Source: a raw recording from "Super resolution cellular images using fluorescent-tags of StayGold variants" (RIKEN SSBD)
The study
The archive collects live-cell images made with fluorescent tags, mainly variants of the green protein StayGold, in several human and monkey cell lines. In human HCT116 colon carcinoma cells, the condensin I subunit CAP-H was tagged at its own gene by CRISPR-Cas9 with either td5oxStayGold or mClover3.

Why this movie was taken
It is a photostability test of the mClover3 tag under continuous volume imaging, in a field that includes prometaphase cells. The cells are genome-edited line #899, tagged at the C terminus of CAP-H. Grey, the only channel, is CAP-H-mClover3 fluorescence (488 nm excitation); there is no DNA marker. Spinning-disk confocal, 100x/1.5 NA oil objective. Each frame is a cropped maximum-intensity projection of a thin stack (2.5 µm range, 0.25 µm steps), so only a slab of each cell is seen. 40 frames, 7.33 s apart by the file's timestamps (the archive lists 6.9 s), 0 to 286 s. The field is 52.5 µm wide, enlarged 2x. Contrast is fixed (gamma 0.7), with light smoothing and no bleaching correction. No stimulus is recorded; whether the cells were synchronized is unknown.

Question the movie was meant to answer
How does the CAP-H-mClover3 signal behave under repeated volume imaging?

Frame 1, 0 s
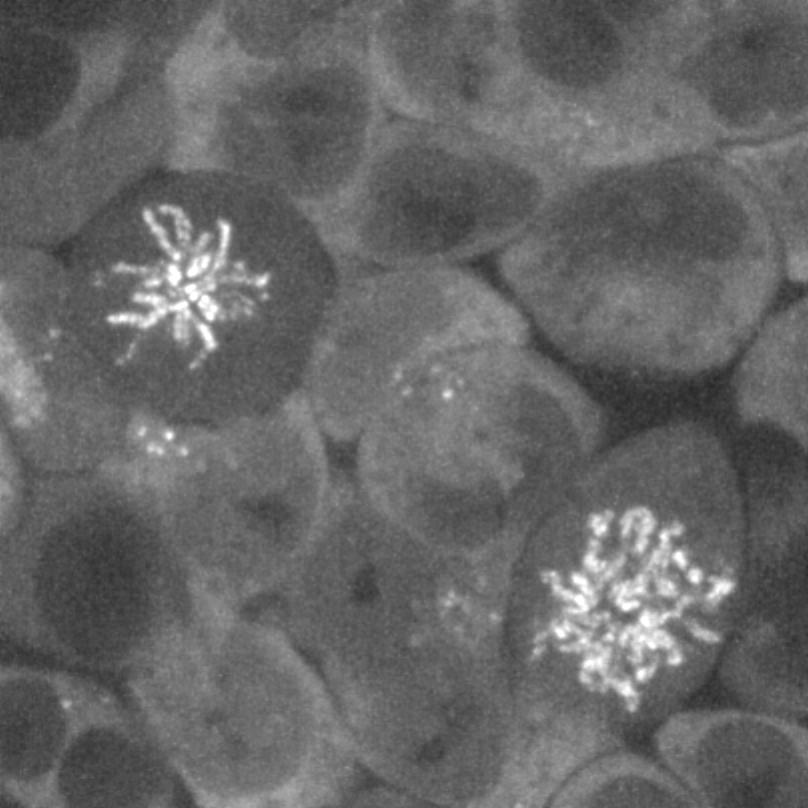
CAP-H is the kleisin subunit of condensin I, the ATP-driven complex thought to extrude DNA into loops and so compact and stiffen mitotic chromosomes. In human cells, condensin I is known to stay mostly cytoplasmic in interphase and to reach chromatin only after the nuclear envelope breaks down (PMC6028534). Both states are visible here: the interphase neighbours hold CAP-H-mClover3 in the cytoplasm around darker nuclei, whereas two rounded mitotic cells have loaded it along the axes of their chromosomes.

The mitotic cell beside the upper-left neighbours has its chromosomes in a rosette, arms radiating from a crowded centre, which suggests prometaphase or metaphase seen roughly along the spindle axis. The lower-right cell carries a wider tangle of bent, looped chromosomes and is probably in prometaphase. Their soluble pools are almost equally low, about two thirds of the brightness of interphase cytoplasm, consistent with much condensin having moved onto chromosomes, although rounding also changes how much cell lies in the slab. With equal pools and only a slab of each cell in view, neither cell can be called the more advanced. The bright perinuclear specks in some interphase cells may be autofluorescent lysosomes rather than condensin.

The experiment asks how long mClover3 survives repeated excitation. Loss of signal shared by chromosomes and cytoplasm would point to bleaching; loss confined to chromosomes could mean condensin unloading or movement out of the slab.

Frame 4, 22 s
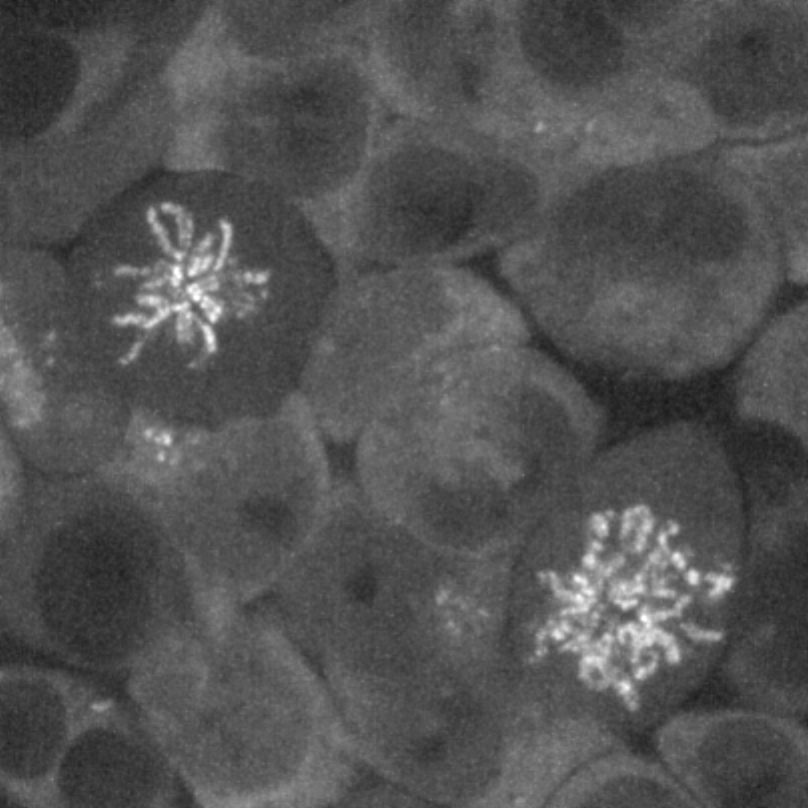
Bleaching is already the best explanation for the first loss of signal: within 22 s CAP-H-mClover3 loses about a quarter of its brightness in the cytoplasm of mitotic and interphase cells, and about a fifth on the mitotic chromosomes, whose brightest points start off clipped and so hide some of the loss. Condensin I unloading would dim the chromosomes while brightening the mitotic cytoplasm around them, but that cytoplasm dims as well. CAP-H still traces the chromosome axes, so the dimming reflects fewer emitting fluorophores more than loss of the complex.

The chromosomes keep their overall arrangement while individual arms shift slightly. In the rosette, an arm on the lower-left side becomes easier to follow, and in the tangled cell a peripheral arm swings a little. Spindle forces and thermal motion probably cause this, with some arms moving through the slab. Neither cell separates its chromatids.

The interphase specks rearrange within seconds and fade from the central cell, while a streak appears in a small cell at the lower left. This fits moving vesicles, possibly lysosomes, though bleaching may also contribute to the fading.

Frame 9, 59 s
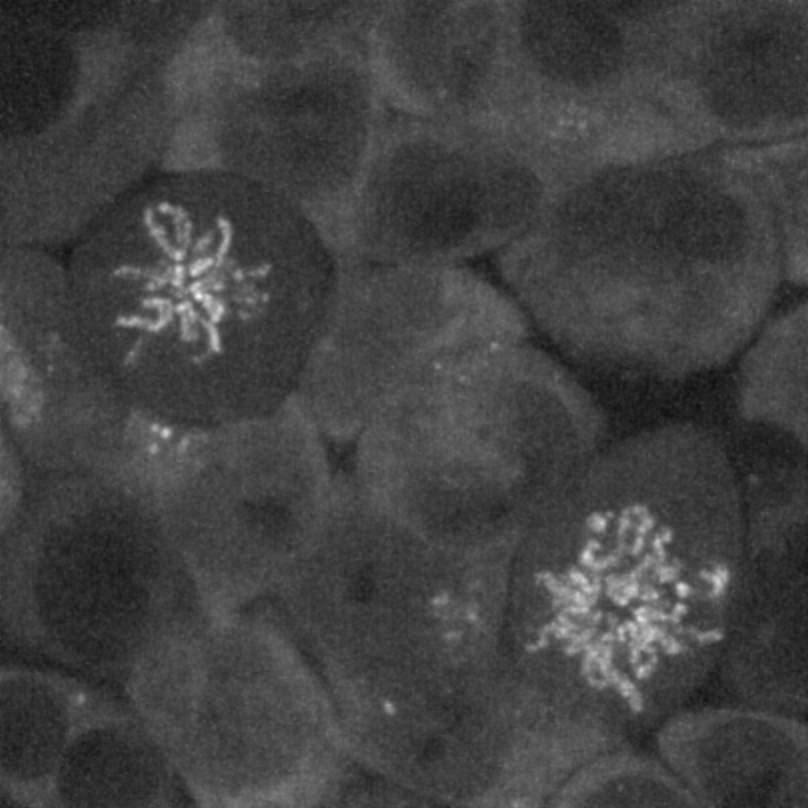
Bleaching continues to set the signal level: CAP-H-mClover3 loses more brightness on both sets of chromosomes and in the interphase cytoplasm, while the mitotic cytoplasm again fails to brighten. In other human cells, condensin I exchanges between chromosomes and cytoplasm over minutes, but exchange would rescue little here because the light reaches the soluble pool too.

The condensin-marked axes stay thin and continuous, so the chromosomes seem to keep their scaffold. In the tangled cell, the chromosome pointing away from the mass on its lower side comes to look like a straighter rod, and neighbouring loops change shape, probably through spindle forces and rotation through the slab. An outlying chromosome clump stays at the edge, consistent with incomplete congression. In the rosette, the lower-left arm tip fades more than its neighbours, probably by leaving the slab. Neither cell enters anaphase.

The interphase specks now stand out from their dimming cytoplasm, and new ones appear. This favours mobile, autofluorescent vesicles over condensin, without proving it.

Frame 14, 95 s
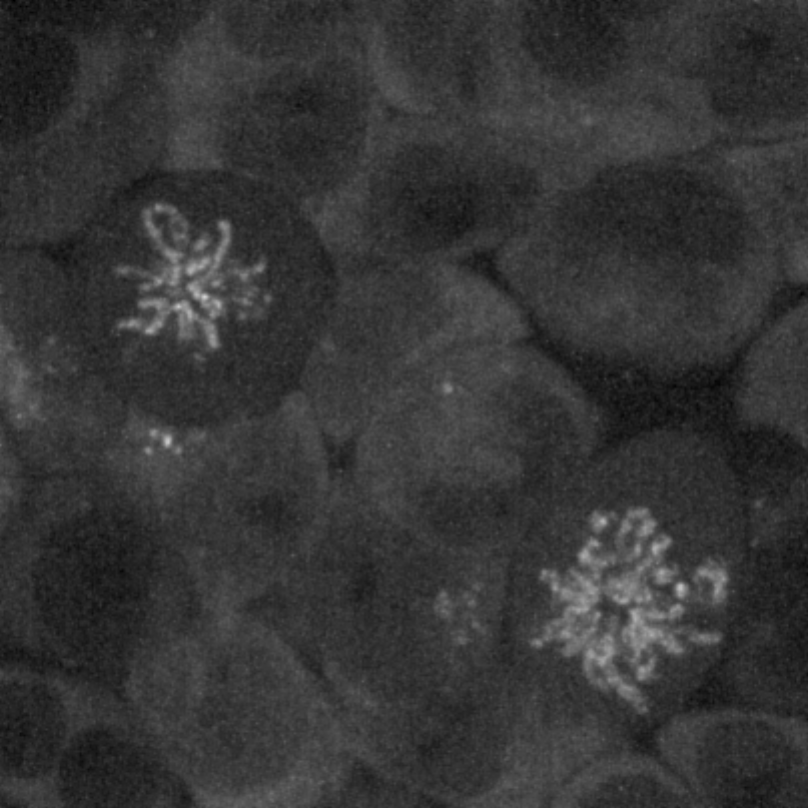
The outlying chromosome clump in the lower-right cell opens out: the compact hook marked by CAP-H becomes a clear arch by about 81 s and remains one. Condensin I thus still marks a continuous axis, while the chromosome probably turns or bends under microtubule forces. It gains no obvious ground toward the main mass, so congression is not visible here. The other chromosomes radiate around a small dark centre, so "tangle" undersold their order; this could be a prometaphase ring around the spindle, seen nearly end-on.

The rosette keeps its layout, but its lower-left arm tip disappears, probably by leaving the slab as bleaching lowers the remaining signal. CAP-H-mClover3 dims gradually on chromosomes and in interphase cytoplasm, still favouring bleaching over unloading. One interphase speck travels before vanishing and another appears in the central cell, again fitting moving vesicles. Neither mitotic cell separates its chromatids.

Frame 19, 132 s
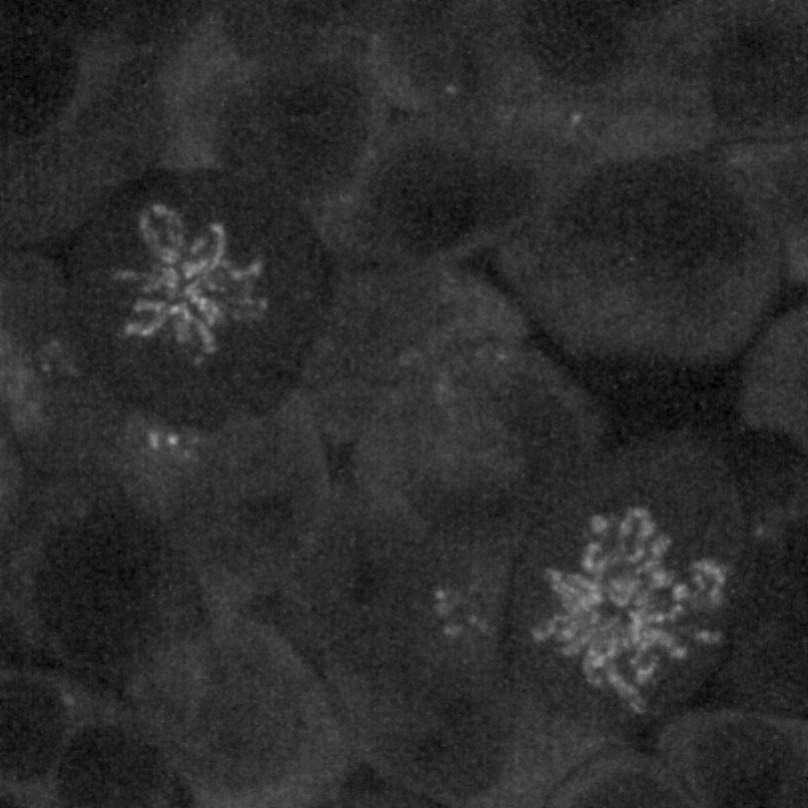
Both mitotic cells remain before anaphase, with CAP-H still tracing the chromosome axes and no sister sets moving apart. In the lower-right cell, the outlying arch keeps its shape and its gap from the main mass, so this chromosome still shows no net congression over more than half a minute. Around it the chromosomes shift locally: on the side away from the arch, arms resolve into a wedge, and the rod below the arch loses its visible link to the mass. Rotation or tilting through the slab, probably under microtubule forces, explains this better than breakage. The rosette barely rearranges.

CAP-H-mClover3 keeps dimming gradually on chromosomes and in interphase cytoplasm. The rosette cell's outline also blurs into its neighbours, as expected if bleaching takes the soluble signal toward a common background. Chromosomes stay readable because condensin is concentrated there.

A speck appears in a lower interphase cell by 103 s, shifts slightly and is gone by 125 s, consistent with a vesicle crossing the slab.

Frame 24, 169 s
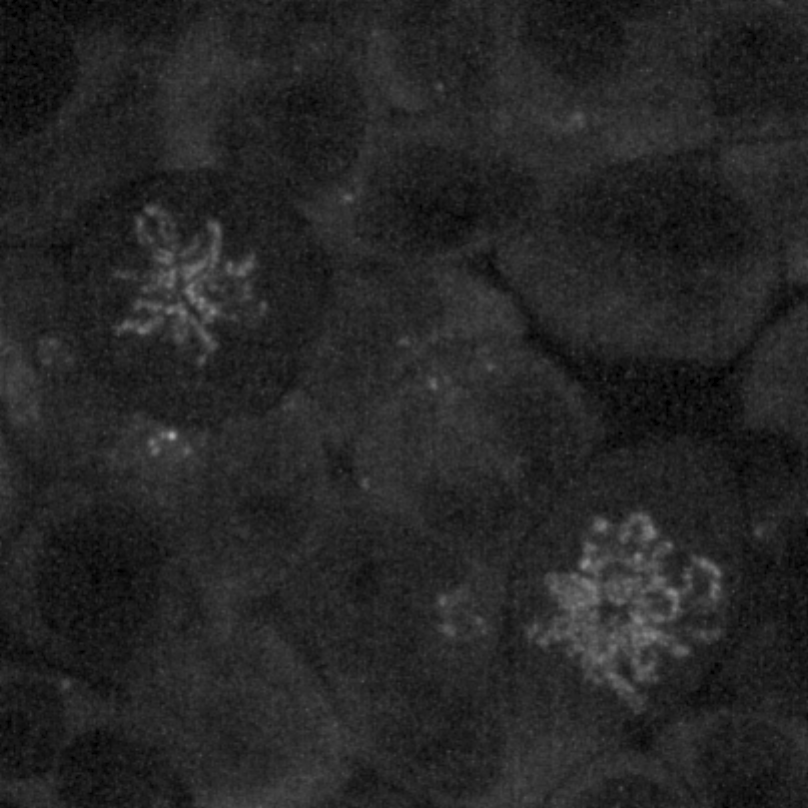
The lower-right cell's chromosomes are still being turned or shifted in depth without separating. Mostly between about 147 and 161 s, the outlying arch opens into a wider bracket, the spots between it and the main mass fade, and a curved CAP-H axis becomes clear on the facing side of the mass, next to the dark centre. Because these changes nearly coincide, tilting of the chromosome group or a small focus shift seems likelier than separate bending of each chromosome. The clearer centre modestly supports the ring-like prometaphase reading, but the arch shows no net congression.

In the rosette, arms on the side facing the cell interior fade, the lower one to little more than a spot, while others stay readable. Local loss like this fits arms leaving the slab, on top of bleaching. Chromosomes and interphase cytoplasm keep dimming together, and mitotic cytoplasm still does not brighten, so widespread condensin unloading remains unsupported.

Specks in the central cell become more distinct as its cytoplasm dims, again consistent with vesicles.

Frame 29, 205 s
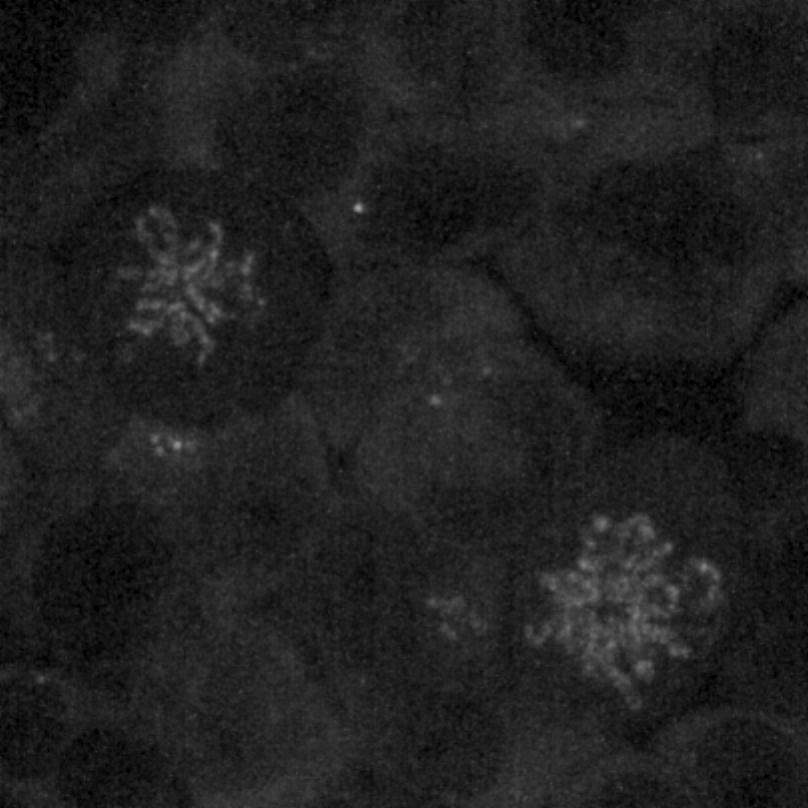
The lower-right cell keeps reorienting its chromosomes without bringing the outlier in. The outlying CAP-H axis turns from a bracket into a narrower loop by about 176 to 191 s, then a hook, but its outer edge stays put, so there is still no net congression. The rod below it fades to roughly half its brightness relative to the other chromosomes and is barely visible by 205 s, more than shared bleaching explains. The dark centre is clearest near 183 s and narrows to a slit by 205 s without closing, while the curved axis beside it breaks into spots. Chromosomes crossing the slab, through tilting or a small focus shift, probably explain these changes. A centre that changes width this readily gives only modest support for a prometaphase ring.

In the rosette, the lower-left arms shorten and those facing the cell interior are redrawn as a row of spots, again probably through movement in depth. Neither cell enters anaphase.

CAP-H-mClover3 continues to bleach, and finer axes begin to merge into noise. One interphase speck beside the rosette cell instead brightens after drifting about 1 µm, which fits a vesicle coming into focus better than condensin.

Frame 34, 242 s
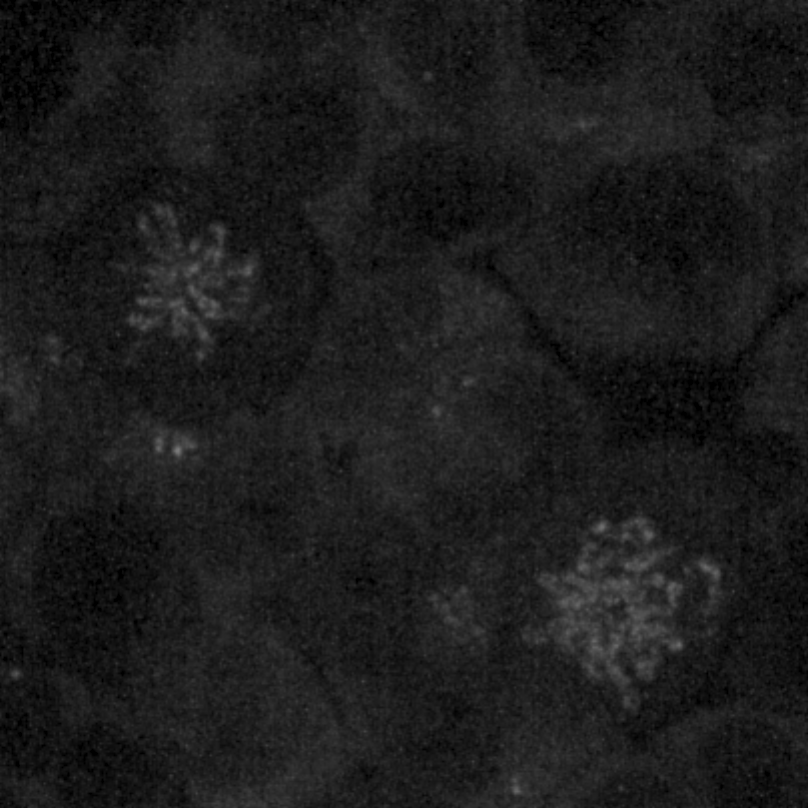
The lower-right cell still holds its outlying chromosome away from the main mass, so it remains before anaphase with no visible congression. This outlier's CAP-H axis first shrinks to a short hook near 220 s, then its outer side lengthens again by 242 s without moving closer. That reversal fits a chromosome tilting in and out of the slab, probably under microtubule forces, better than lasting bending. Meanwhile a curled arm on the opposite edge fades to a faint trace, again probably through depth change on top of bleaching, and the dark centre shrinks as axes cross it.

In the rosette, the lower-left arm tip, missing for about two minutes, is faintly back from about 213 to 220 s. A looped arm comes to look like two nearly parallel strands, and the spots facing the cell interior join into a stubby arm. Arms that return this way had probably left the slab rather than lost their condensin. Sister chromatids do not separate.

CAP-H-mClover3 keeps dimming slowly, and mitotic cytoplasm still does not brighten. The speck beside the rosette cell flickers and drops out of view at 242 s, while one at the lower left shifts about 1.5 µm between 213 and 220 s, then stays nearly still, as intermittently transported vesicles would.

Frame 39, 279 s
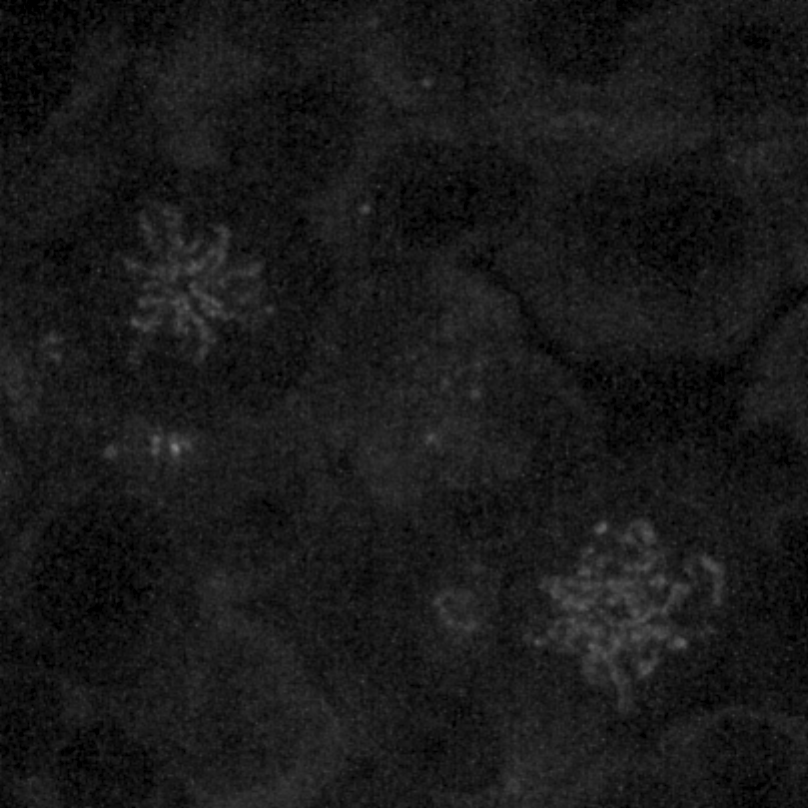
Both mitotic cells are still before anaphase, and bleaching has left CAP-H-mClover3 weak but still concentrated enough on the chromosomes to trace their axes. In the lower-right cell, the outlier's inner side fades within about 15 s, leaving a curved rod whose outer edge shifts only about 0.2 µm, so it shows no net congression. On the facing side of the mass, a diagonal axis becomes continuous by 271 to 279 s. The lower rod, almost invisible at 242 s, re-emerges faintly by about 264 s and reaches back toward the mass, which fits a chromosome tilting through the slab better than breakage. The rosette's left arm and those facing the cell interior also become easier to separate, probably through small depth changes.

The lack of anaphase does not demonstrate light-induced arrest: in the companion recording of td5oxStayGold-tagged HCT116 cells, a cell that starts loading condensin I within the first few minutes is still before anaphase about 25 min later.

The speck beside the rosette cell is back close to its earlier position by 249 s, brightens toward 264 s, then dims without disappearing, as a vesicle bobbing through the slab would. A cluster beside the lower-right mitotic cell resolves into a ring about 2.5 µm wide, perhaps vesicles around an organelle or a vacuole rim.

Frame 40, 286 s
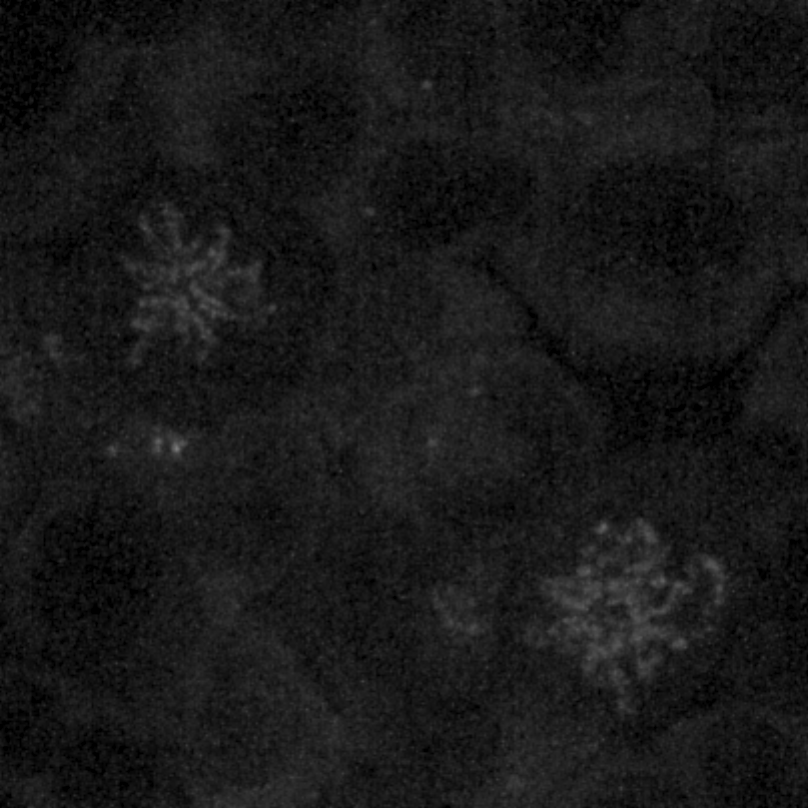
Both mitotic cells end the recording before anaphase, their chromosomes still marked by CAP-H and no sister sets moving apart. In the lower-right cell, the outlier's axis regains a curved inner end and a faint lower extension within one interval, while its outer edge stays put. This again fits tilting through the slab, with no net congression. The lower rod remains only a faint string of spots, as expected of a dim axis close to noise. In the rosette, the lower-left arm is easier to follow to its tip, supporting the view that it had left the slab earlier.

The ring beside the lower-right cell loses its upper side and becomes a patchy arc, so a loose vesicle cluster now seems likelier than a vacuole rim.

Over the whole movie, CAP-H-mClover3 falls to roughly 15% of its starting brightness on chromosomes and 12 to 14% in cytoplasm, as bleaching predicts. The chromosomes fade no faster than the cytoplasm around them, so condensin I occupancy probably holds. The molecules themselves may well have changed: in HeLa cells, condensin I stays on metaphase chromosomes for only about 2 min (PMC6028534), so the bound and soluble pools would mix and bleach together. The reporter is now too weak to resolve the finer axes reliably.

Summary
Condensin I compacts and stiffens mitotic chromosomes, in current models by extruding DNA loops. CAP-H-mClover3 shows both of its known states: mainly cytoplasmic in interphase neighbours, and concentrated along chromosome axes in two mitotic cells. One mitotic cell holds a radial rosette, probably prometaphase or metaphase seen near the spindle axis. The other, at the lower right, has looped chromosomes and an outlier, and is probably in prometaphase.

From 0 to 59 s, CAP-H lost about 40% of its brightness on chromosomes and somewhat more in cytoplasm, while the axes stayed readable. The outlier opened into an arch by about 81 s and a wider bracket by about 161 s, then became a loop and a hook by 205 s, without congressing. The rod below it faded out by about 205 s and faintly re-emerged by about 264 s. In the rosette, the lower-left arm tip was lost by 95 s and was faintly back from about 213 to 220 s, probably through movement in depth. Neither cell entered anaphase. By 286 s CAP-H still marked both chromosome sets, but only faintly, so condensin I occupancy probably held while its reporter bleached.

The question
CAP-H-mClover3 fades severely under repeated volume imaging. Once the display gamma is undone, chromosomes keep about 60% of their starting signal at 59 s, 30% at 169 s and 15% at 286 s; cytoplasm keeps slightly less at each time. The half-time is roughly 60 to 80 s in both. Mitotic cytoplasm shows no sustained brightening and chromosomes do not fade faster than it, so bleaching explains the loss better than condensin unloading. In HeLa cells, condensin I stays on metaphase chromosomes for only about 2 min (PMC6028534), so bound and soluble pools would mix and should bleach in step.

The half-time is approximate: the display's black level is unknown, the brightest chromosome points are clipped in the first frames, and chromosomes cross the thin slab. Without a matched field imaged rarely, a biological contribution cannot be excluded, and this movie alone cannot compare mClover3 with StayGold. In other work on a spinning disk, with emission rates matched, StayGold outlasted mClover3 by more than twentyfold (PMC10918099).

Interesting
1. *Equal soluble pools in two differently arranged mitotic cells.* At 0 s, the cytoplasm of the two cells matches within a few percent, at about two thirds of interphase brightness. In the companion td5oxStayGold recording, cytoplasm falls by roughly 40 to 50% while condensin I loads over about 10 min, so both cells here may have done most of their prometaphase loading. Confidence is low to moderate, because depth, rounding and expression also matter. Calibrated whole-cell imaging with a DNA dye, timed from nuclear envelope breakdown, would test it.

2. *A mobile outlier that does not congress.* Its axis changes shape repeatedly while its outer edge stays about 7 µm from the centre of the main mass, drifting inward by less than 1 µm over the first 160 s and partly back later. It may be attached near a pole or waiting for stable attachment. Confidence is high in the lack of net movement, low in the cause. Kinetochore and microtubule markers, with low-light imaging through mitosis, would test it.

3. *Specks that outlast the cytoplasm.* Interphase specks below the rosette cell keep about half their contrast at 286 s, when the cytoplasm around them is down to about 15%, and some specks elsewhere move. Autofluorescent lysosomes are plausible (moderate confidence). Untagged parental cells, a lysosome dye and emission spectra would distinguish them from tagged protein.

